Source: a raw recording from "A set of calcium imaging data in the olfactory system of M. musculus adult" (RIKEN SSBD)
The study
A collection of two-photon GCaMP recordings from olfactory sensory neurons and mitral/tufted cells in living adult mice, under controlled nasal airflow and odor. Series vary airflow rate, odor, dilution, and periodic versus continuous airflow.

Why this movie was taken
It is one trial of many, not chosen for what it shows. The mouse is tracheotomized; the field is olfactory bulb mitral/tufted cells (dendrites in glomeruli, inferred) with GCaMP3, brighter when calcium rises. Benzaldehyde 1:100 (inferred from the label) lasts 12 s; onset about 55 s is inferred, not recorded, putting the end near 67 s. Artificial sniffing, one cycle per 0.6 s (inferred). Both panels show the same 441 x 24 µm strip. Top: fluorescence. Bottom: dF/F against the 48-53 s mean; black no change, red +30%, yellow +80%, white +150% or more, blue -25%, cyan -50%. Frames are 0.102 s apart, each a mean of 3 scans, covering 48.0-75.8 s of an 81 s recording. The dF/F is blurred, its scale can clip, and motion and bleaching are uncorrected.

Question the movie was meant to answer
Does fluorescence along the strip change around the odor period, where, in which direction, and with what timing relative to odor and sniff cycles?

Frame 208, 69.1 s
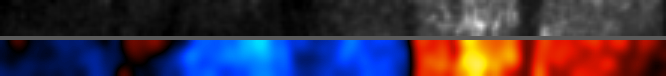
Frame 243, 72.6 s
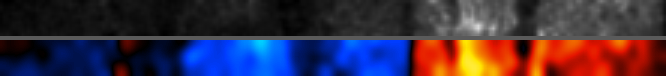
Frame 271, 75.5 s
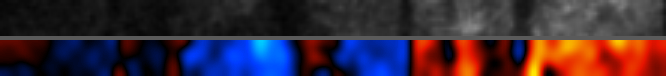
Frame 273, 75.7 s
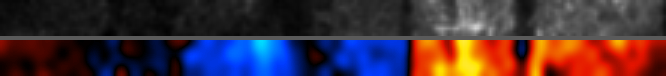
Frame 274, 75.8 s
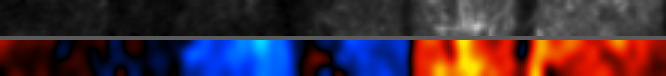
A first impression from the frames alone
After missing about one sniff, the third glomerulus restarts sniff-locked pulses that grow and last nearly 9 s past the inferred odor end. Seen: peaks average about 30% at 67.9 s, 43% at 68.6 s and 57% at 69.1 s, with the core near 100% at 70.9 s, then a slow decline. Before odor this unit hardly followed airflow. GCaMP3 decay cannot create new pulses. Inference: residual odor is the simplest cause, but clearance alone should give falling pulses, so growth suggests recovering receptor sensitivity, waning inhibition, an off-type response or changed odor delivery after valve closure.

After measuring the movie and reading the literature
Smell centre keeps pulsing after odor ends
In one recording from a mouse's smell centre, the spot that responded most strongly to benzaldehyde showed no visible pulse for about one artificial sniff when the odor ended, then pulsed again with every sniff until the clip ended some eight seconds later; the cause is untested, and leftover odor is the simplest guess.

First, what is missing. There is no odor trace, clean-air control, sensory-axon recording or repeat, so nothing here tests a cause. The claim covers one glomerulus in one movie: 1 of 4 odor-excited units shows the whole sequence.

The event itself is seen. The target barely follows airflow before odor (0.024, against 0.237 and 0.191 in two airflow-following neighbours). Its last odor peak is at 66.74 s; fluorescence then falls without a bump to 67.65 s. Decay correction makes the intervening cycle weaker than the next for every time constant tried, but the near-zero value depends on a constant fitted to the same fall, so a weak hidden pulse remains possible. Pulses then return at 0.600 s, a little under half their odor-period size, and are still there in the last frame.

Do they grow? Peaks rise through 0.29, 0.41 and 0.55 to 0.69. The rise in peak height is supported (p = 0.04 for three, 0.037 for five without the outlying 70.9 s pulse), steeper than any later run or the odor period. The rise in trough-to-peak size is not significant. Peak heights afterwards decline slowly, as first reported (p = 0.008 without the outlier).

Lateral shift correction leaves the pulses intact. Simulated three-scan averaging varies a constant train by only 3%, and texture and neighbour brightness do not suggest focus change. Depth was not recorded.

My best guess, at 45%, is leftover odor acting on a recovering circuit. The target's post-odor phase is nearer its odor phase than its airflow phase, and neighbours are still recovering. Against this, only 2 of 4 excited units keep roughly their odor phase; another (x 125-165) moves from 270 to 62-67 degrees, and all four converge on 52-111 degrees early after odor. A common airflow drive with altered gain could do that (25%). Altered delivery remains possible (20%), but the unit at x 125-165 does not clearly skip a cycle, contrary to what I first wrote.

The closest paper opened, PMC13066794, reports post-odor activity persisting in mouse glomeruli, but inverted relative to the odor response. The probable source paper could not be read. What is left as new is the gap-then-rise sequence in a single unit, an unrepeated case of a known kind.

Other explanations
1. Lasting change of bulb gain or a post-odor afterimage, clean airflow now driving this unit: about 25%. FOR: faint pre-odor airflow signal exists; pulses last to the end; silenced neighbours show long after-effects; all 4 excited units have early post-odor phases of 52-111 deg whatever their odor phase, which a common airflow drive could give. AGAINST: about 70 deg from the target's pre-odor phase, though excitability can shift latency.

2. Altered delivery at valve closure (interrupted flow, leak or second odor rise): about 20%. FOR: large pulse at 70.9 s shared by target and leftmost unit. AGAINST: the unit at x 125-165 does not clearly miss a cycle in the fuller test (modulation 3.84 at its 67.3 s cycle, 3.94 next). This replaces my earlier statement, which relied on cycle windows aligned to another unit. Cycle strengths do not correlate between target and leftmost unit (rho 0.17, p 0.58). Airflow-following glomeruli are silent then, so flow cannot be checked.

3. Motion, focus, averaging or indicator decay: about 5%. See tried_and_rejected.

4. Pure off-response: about 5%. This is the strongest ON unit.

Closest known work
Nearest that I opened: PMC13066794 (passages), mouse bulb two-photon glomerular imaging with post-odor activity persisting long after odor end, attributed tentatively to release of inhibition. Differs: its post-odor patterns are inverted relative to ON patterns, whereas here the strongest ON unit pulses. Left as new: only the sequence in one unit, a cycle without visible pulse followed by rising sniff-locked pulses; I did not find it in the passages read.
PMC7485133 (passages): review reporting persistent mitral-cell discharge after odor. Same: outlasts odor. Differs: no skipped sniff or growth in those passages.
PMC8059884 (passages): glutamate input that returns slowly after odorant offset, or facilitates. No restart in those passages.
PMC3578271 (passages): OFF responses in juxtaglomerular cells, transient.
PMC4585128 (passages): sensory-neuron adaptation lasting minutes, slower than the 1-2 s rise here.
PMC6397952 (passages): cells signalling concentration decrease.
Patterson et al. 2013, PMC3761593: not available, title only: odor representations 'persist as an odor afterimage'.

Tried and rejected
Lateral motion: slow drift about 3 um after odor; sniff-locked motion 0.155 +/- 0.10 px; correction leaves peaks 0.51, 0.71, 0.95 (raw 0.53, 0.72, 0.97).
Focus (indirect only): peak and trough images correlate 0.990 after odor, fine-texture contrast 0.181 and 0.173, and the neighbour changes by -0.003 while the target changes by 0.460. A local depth change is not strictly excluded; there is no z data.
Averaging of 3 scans: a simulated constant pulse train sampled this way varies only 0.84-0.93 in size (CV 3%), too little for the rise 0.25 to 0.61. Averaging and 0.1 s sampling do limit timing.
Excerpt: the movie stops at 75.8 s of 81 s, so the end is unseen. A fixed baseline affects dF/F size, not pulses. Projection: one plane, so cells and depth are mixed.
Clipping: 0.05% of gray values; the dF/F panel clips in the core during odor, so the gray panel was used.
My earlier claims withdrawn: that the decline is mostly due to the 70.9 s pulse, and that the unit at x 125-165 also skips.
Mucus metabolism of benzaldehyde: searched, nothing testing it here.

